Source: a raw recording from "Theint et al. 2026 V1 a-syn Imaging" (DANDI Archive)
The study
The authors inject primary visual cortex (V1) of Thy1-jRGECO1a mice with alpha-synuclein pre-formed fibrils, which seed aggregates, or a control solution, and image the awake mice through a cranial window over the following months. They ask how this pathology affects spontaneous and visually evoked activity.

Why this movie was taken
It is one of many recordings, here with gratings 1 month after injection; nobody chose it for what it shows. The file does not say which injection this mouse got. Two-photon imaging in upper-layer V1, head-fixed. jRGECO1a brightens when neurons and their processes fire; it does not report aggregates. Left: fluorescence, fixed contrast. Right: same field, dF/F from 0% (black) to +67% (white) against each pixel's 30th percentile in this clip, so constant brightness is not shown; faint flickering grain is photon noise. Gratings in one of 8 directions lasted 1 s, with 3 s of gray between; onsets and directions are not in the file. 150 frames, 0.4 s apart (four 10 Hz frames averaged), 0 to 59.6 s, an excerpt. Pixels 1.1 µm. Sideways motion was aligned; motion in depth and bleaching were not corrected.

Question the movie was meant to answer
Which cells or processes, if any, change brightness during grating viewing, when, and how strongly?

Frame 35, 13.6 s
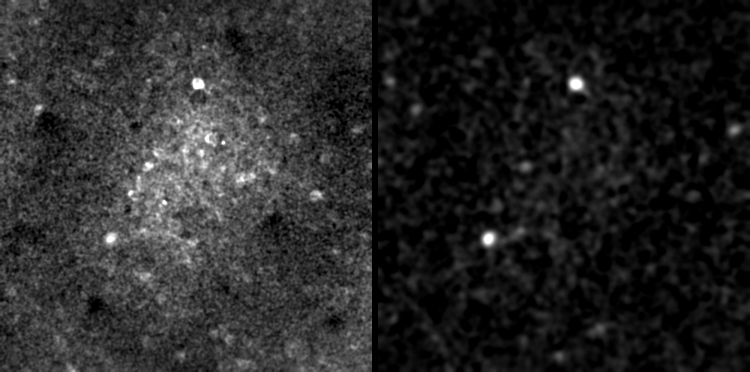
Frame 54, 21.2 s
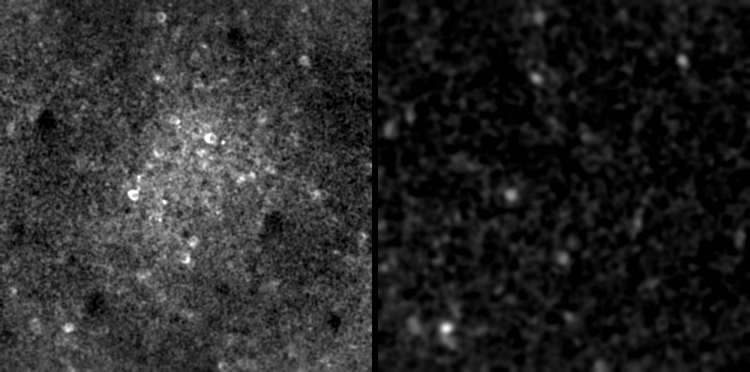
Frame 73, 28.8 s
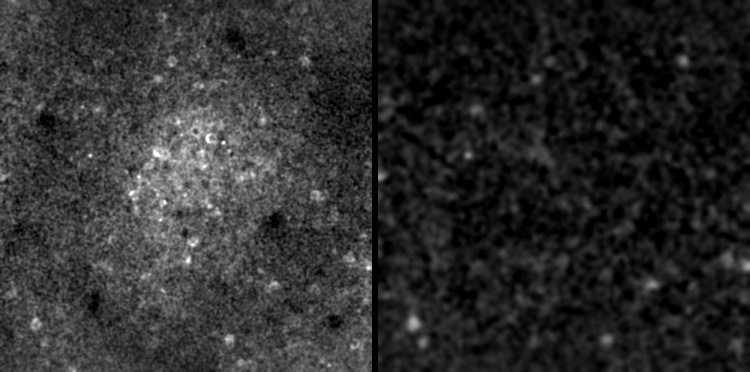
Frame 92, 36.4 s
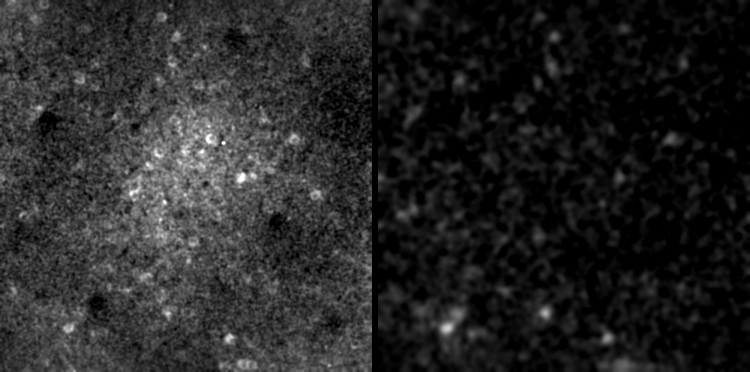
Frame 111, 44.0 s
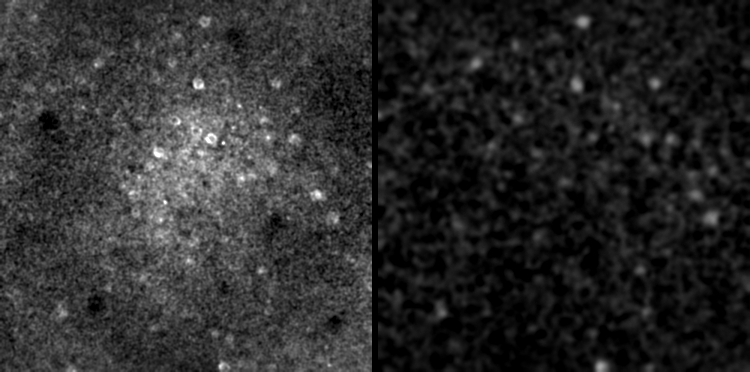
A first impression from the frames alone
One neuron repeats a two-burst sequence 32 s later: 11.6-12.4 s then 13.6 s, and 43.2-44.0 s then 45.6 s. At matching positions on the sheets, this cell is bright at 11.6 and 13.6 s and again at 44.0 and 45.6 s. The notes have it near baseline by 13.2 s, so the first pair is two bursts rather than one slow decay. Repetition of both timing and order after eight 4 s cycles is more specific than single peaks recurring, and fits a neuron that answers one grating direction early and fires again after offset. The other strong cell at 13.6 s does not return at 45.6 s, so the whole frame does not simply repeat. Onset and offset assignments are inference because the stimulus times are missing. The cell also flares at 50.0 s, and the focus changes at 45.2-45.6 s.

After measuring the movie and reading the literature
Neuron silent during gratings, fires just afterwards
One nerve cell in a mouse's visual cortex stayed quiet in all 15 time windows when striped patterns were probably on the screen and lit up just afterwards in 9 of them, so its apparently repeated 'two-burst sequence' is better read as gray-screen activity, a pause, and firing after the pattern.

First, what could not be tested: the file has no stimulus log, so grating times are inferred, and a late response cannot be told from an offset response because every grating lasts 1 s.

The bursts are real. A ring-shaped soma rises to 46% at 11.6-12.0 s, returns to 3% by 13.2 s and jumps to 66% at 13.6 s; it does something similar at 42.8-44.0 and 45.6 s. Footprint and position are those of one cell, with no focus jump. Thy1-jRGECO1a half-decay is under 0.2 s, so these are separate episodes.

The special 32 s doublet is weak. The stimulus order does seem to repeat: all 4 grating movies show a population peak at 32 s, and 0 of 2 spontaneous movies do. But this cell's first burst peaks earlier on the second pass and is split, its waveform matches the 32 s copy (0.45) no better than other 4 s multiples (0.47, 0.48), and similar late events occur at 22, 26, 34, 42, 50 and 58 s. The excerpt holds only two passes.

Phase in the 4 s cycle explains more. In the bins where 25 independently chosen repeatable cells brighten, this cell exceeds 15% in 0 of 15 cycles; in the next two bins it does so in 9 of 15. The step holds in raw soma signal, odd and even cycles, both parts of the movie, and without the doublet cycles (P=0.00015); the surround shows none. The first burst then falls mainly before a grating and the second just after it. The reader's post-offset half is supported, the early-response half is not.

Against this: 6 of 15 cycles lack the event, late gray is often active too, a stricter index ranks the cell fourth of 150 at p=0.008, the signal in the grating window sits at the quiet level rather than below it, and event size follows field brightness (r=0.57) and pre-grating activity (r=0.70). Repeats of the presumed direction agree weakly (r=0.38, 7 pairs). Similar ROIs number 5, 0, 12 and 2 of 150 in the four grating movies on the looser test, none in the same mouse's other movie, so I claim one cell, not a class.

Processing is unlikely to create it: averaging four 10 Hz frames blurs timing by 0.4 s and clipping lowers peaks, but neither produces a phase-locked gap in one soma. The 30th-percentile dF/F panel was not used.

The nearest opened paper reports V1 cells suppressed by contrast; OFF responses are called well known. What is left is one example. The preprint could not be opened, and nothing here bears on fibrils.

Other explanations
1) First reader: one direction gives an early plus a post-offset response. The first burst falls mainly before inferred onset, and the grating bins are silent in 15 of 15 cycles; needs the clock wrong by over 1 s. About 7%.
2) Long-latency response to the grating (about 1.2 s after inferred onset) rather than to its end. Every grating lasts 1 s, so this cannot be separated; no test possible here. About 15%.
3) Arousal or running bursts alone. For: pre- and post-grating strength co-vary (r=0.70; 0.64 detrended; 0.52 without the doublet cycles), and post strength follows field brightness r=0.57. Against: phase locking holds in odd, even, first and last cycles. About 7% alone, likely a modifier; no running or pupil record.
4) Focus, motion or another soma: checks and the flat ring argue against. About 1%.
5) Repeated or spliced frames: the cell's own two passes differ. Excluded.
6) Direction tuning of the post-grating event: pairs 32 s apart correlate only 0.38 (n=7 pairs, e.g. 0.04 vs 0.63). Not shown.

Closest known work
Nearest: PMC7591255 (2020; passages opened) counts mouse V1 cells, by Cre line, suppressed by contrast (gratings below blank). Same: less activity with gratings than gray. Differs: known stimuli, many trials; the passages read describe no offset burst.
PMC4537103 (2015; passages opened): delayed reactivation after a brief grating flash in awake mouse V1, and mentions the 'well-known OFF response'. Same: firing after the stimulus. Differs: brief flashes; no evident late LFP with flashes over 200 ms, so an ordinary OFF response fits a 1 s grating better.
PMC8655498 (2021; passages opened): V1 units fire when drift unexpectedly stops. Differs: the grating stays on; explained by preference for slow speeds.
PMC6181368 (passages opened): Thy1-jRGECO1a half-decay 110-180 ms, so the bursts are separable. PMC11039481 (passages opened): not relevant.
Left as new: only this example in this dataset.

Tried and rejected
Spliced frames; motion and focus; ring subtraction making the gap (raw soma agrees); exact 32 s doublet; direction tuning of the post-grating event (r=0.38, n=7 pairs). Pre-grating bursts 32 s apart correlate 0.90 (6 pairs), but one large pair dominates, so not read as tuning. Same cell in the mouse's other movies: no match. A general class of such cells: strict index near chance; the looser test finds 5, 0, 12, 2 of 150, but in other movies it may count slow responders. Clock checks against: in mouse 307 the ROI-mean rhythm peaked at 0.315 Hz although global brightness gave 0.247 Hz; inferred response time in recording time is 3.1, 3.1, 2.9 s modulo 4 in three movies but 0.5 s in rec_16235813.

